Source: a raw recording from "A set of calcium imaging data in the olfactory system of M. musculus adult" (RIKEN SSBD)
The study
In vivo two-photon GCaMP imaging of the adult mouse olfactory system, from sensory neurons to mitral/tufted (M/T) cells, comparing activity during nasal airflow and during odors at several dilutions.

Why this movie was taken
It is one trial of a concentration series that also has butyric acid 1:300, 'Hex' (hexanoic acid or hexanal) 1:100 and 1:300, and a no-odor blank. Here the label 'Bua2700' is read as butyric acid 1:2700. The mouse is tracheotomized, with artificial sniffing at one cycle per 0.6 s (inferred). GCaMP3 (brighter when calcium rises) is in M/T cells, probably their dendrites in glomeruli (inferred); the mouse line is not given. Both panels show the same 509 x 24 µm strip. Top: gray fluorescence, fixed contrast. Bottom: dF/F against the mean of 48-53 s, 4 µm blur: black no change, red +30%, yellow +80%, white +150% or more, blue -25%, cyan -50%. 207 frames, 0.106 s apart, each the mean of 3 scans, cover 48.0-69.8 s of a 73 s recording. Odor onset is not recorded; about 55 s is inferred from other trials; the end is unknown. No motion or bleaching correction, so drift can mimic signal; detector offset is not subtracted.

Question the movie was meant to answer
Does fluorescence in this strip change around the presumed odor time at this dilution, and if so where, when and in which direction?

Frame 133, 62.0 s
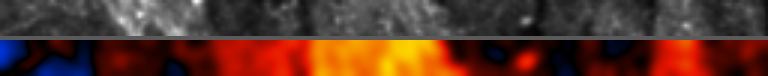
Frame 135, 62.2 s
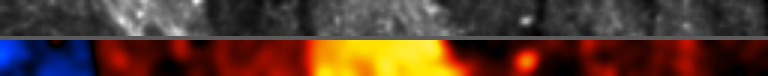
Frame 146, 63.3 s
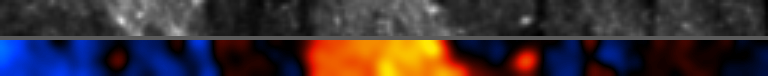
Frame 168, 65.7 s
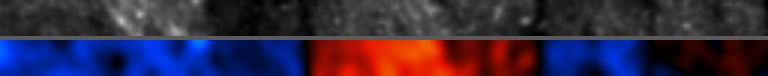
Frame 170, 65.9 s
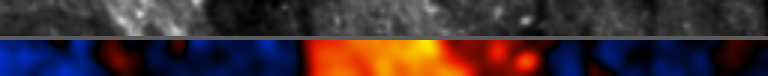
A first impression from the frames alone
Two glomerulus-sized territories excited together have opposite aftermaths: one drops below baseline and loses its sniff rhythm, the other stays raised for about 8 s. Frames: both territories jump in the same 0.1 s step at 55.1 s. By 62.0 s the first leader is below baseline, then stays around -12 to -18% with little cycling until about 68 s, while the middle falls only slowly from about +60-75% to +17-20% at the end. Established knowledge: GCaMP3 decay is too fast to explain an 8 s tail, and M/T suppression can follow excitation. Inference: the offset response is set separately in each glomerulus, by receptor deactivation, presynaptic inhibition or local M/T inhibition. Loss of rhythm as well as mean suggests that airflow-driven activity is suppressed. Slow tissue displacement after the odor is the main alternative.

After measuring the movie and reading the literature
One odor leaves opposite aftereffects in two glomeruli
In one mouse, after butyric acid ended, one patch of smell-processing tissue fell below its resting signal and lost over half of its rhythm to the artificial sniffs, while another patch excited at the same moment stayed bright and pulsed with every sniff, in 2 of 2 butyric acid trials but not in the blank or in 2 trials with another odor.

Two glomerulus-sized patches of mitral/tufted dendrite, excited together by butyric acid, part ways when the odor ends. This holds in 2 of 2 butyric trials, 0 of 2 Hex trials and 0 of 1 blank, in one mouse and one strip. The mechanism could not be tested here, and the most attractive mechanistic rule failed.

What is seen: both patches pass 4 SD in the same frame (55.09 s). From about 62 s the leader sits 11-16% below baseline, all 12 post-odor cycle means lying outside the pre-odor range. Its 0.6 s rhythm falls from 0.064 to 0.020, then partly recovers to 0.030. The middle patch falls slowly from +55% to +32% in cycle means; the reader's +17-20% at the end is a sniff trough. At 1:300 the leader again sits 13-15% below baseline, while the middle falls from +43% to +12%.

Motion and processing do not explain it. Measured motion predicts at most 0.2% change in the leader, registration changes nothing, and the same averaging and blur leave the blank flat. Focus was not measurable, and a baseline raised by earlier trials is not excluded.

Two facts change the first reading. The middle tail is not a smooth decay: it pulses with each sniff at 8-10 times its former amplitude in this trial and about twice at 1:300, at a shifted phase. It reflects continuing sniff-driven input, possibly residual odorant. And the split depends on odor: with Hex the leader is suppressed during the odor and recovers promptly, the middle has no tail, and the bright patch keeps a pulsing plateau.

The reader's inference that the offset response is set per glomerulus is supported in these trials, as a glomerulus-odor property. The leader's lost rhythm is consistent with less airflow-driven drive. I tested whether a patch's own excitation predicts such loss. It does not: of 12 strongly excited patch-trials with a clear rhythm, 3 lost over half and 6 gained, while 5 of 11 weakly excited ones also ended low. Sensory-neuron adaptation and inhibition from other glomeruli are therefore about equally likely. 'Opposite' is also partly a floor effect, since the middle had little rhythm to lose.

The source paper, probably Iwata et al. 2017 (inferred), was not readable and may plot these traces. The nearest opened paper, PMC8059884, already shows glomerulus-specific slow returns after odor offset and suppression matched by reduced glutamate. What remains, in the passages read, is that the sniff rhythm after odor falls in one glomerulus while it grows in another. This is a new case of a known kind.

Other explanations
1. Residual odorant in nose or line, with different receptor affinities (0.45 as a contributor to the tails; untested). For: tails are sniff-locked, the Hex plateau is flat for 8 s, midR dips then returns (0.04 to +0.35 in Hex100). Against a simple form: the middle tail is larger after 1:2700 than after 1:300, though non-monotonic dose curves could give this.
2. Inhibition of the leader from still-active glomeruli (0.4). For: during Hex the leader shows the same depth and rhythm loss without prior excitation; patches that were barely excited also dip (Bua300 bright, odor +0.05, post -0.10, rhythm ratio 0.34). Against: not graded with the middle tail, absent under Hex tails. Glomeruli outside the strip are unseen.
3. Displacement or focus change (0.03). Against: a check and a check motion predictions; sign depends on odor with sharp borders. Z is not measured.
4. Bleaching or run-down (0.02). Against: flat blank, abrupt start, partial recovery.
5. Sniffing changed after odor (0.03). Against: rhythm grows in one patch and falls in another in the same frames.
6. GCaMP decay alone (0.03). Against: gain of rhythm.
7. Baseline raised by the previous trial, so that 'below baseline' is relative (0.1; untested). For: resting leader brightness differs across trials (gray 0.16-0.27). Against: rhythm falls too, and pre-odor rhythm is alike in all trials (0.060-0.066).
8. Processing (0.03). Averaging 3 scans still samples the 0.6 s cycle 5-6 times; the 4 um blur is far narrower than the patches (about 50-70 um); the unsubtracted offset shrinks dF/F but cannot change its sign. The same processing gives a flat blank. The excerpt hides the end of the tail and anything before 48 s.

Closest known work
Nearest opened: PMC8059884 (passages), glutamate onto MT dendrites. It reports 'prolonged increases that returned slowly to baseline after odorant offset', response patterns differing between glomeruli for one odorant, and MT suppression nearly always matched by reduced glutamate. Same: glomerulus- and odor-specific aftermath. Left as new in the passages read: after offset, the clean-air sniff rhythm falls in one glomerulus and rises in another that was excited with it.
PMC4585128 (opened): after 30 s of odor, M/T glomerular responses are reduced for minutes, attributed to OSN adaptation; tests odor pulses, not airflow rhythm.
PMC6397952 (opened): M/T cells responding to concentration decrements, within sniffs.
PMC11908152 (opened): non-monotonic M/T dose responses, which could explain a larger tail at the lower dose.
PMC3610170 (opened): apparent offset responses can come from sniff bursts; unlikely here given opposite signs in the same frames.
PMC13116878 (opened): basal glomerular activity is partly airflow-driven.
Not open: Patterson, Lagier and Carleton 2013 (PMC3761593), odor afterimage in the bulb; Matsumoto 2009, persistent mitral discharge (title). Either may contain the split; not checked.

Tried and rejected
Own-excitation rule: rejected as a general rule, 3 of 12 lose over half, 6 of 12 gain. Patches with strong airflow rhythm end below baseline: holds in Bua2700, weak in Bua300, not in Hex. A dip as something special to the leader: rejected, dip plus rhythm below half also occurs in Bua2700 dimR and R1 and Bua300 bright and R3 (6 of 32 odor patch-trials, 0 of 8 in the blank, none in Hex; R3's rhythm is near noise). Leader depth following the middle tail: none obvious in two trials. Registration and motion prediction as the cause: no effect. One bright process driving the leader: no. Per-trial period fit on the bright patch was unreliable because its phase jumps, so 0.5985 s was used; absolute phases differ between trials, so only within-trial changes are used.

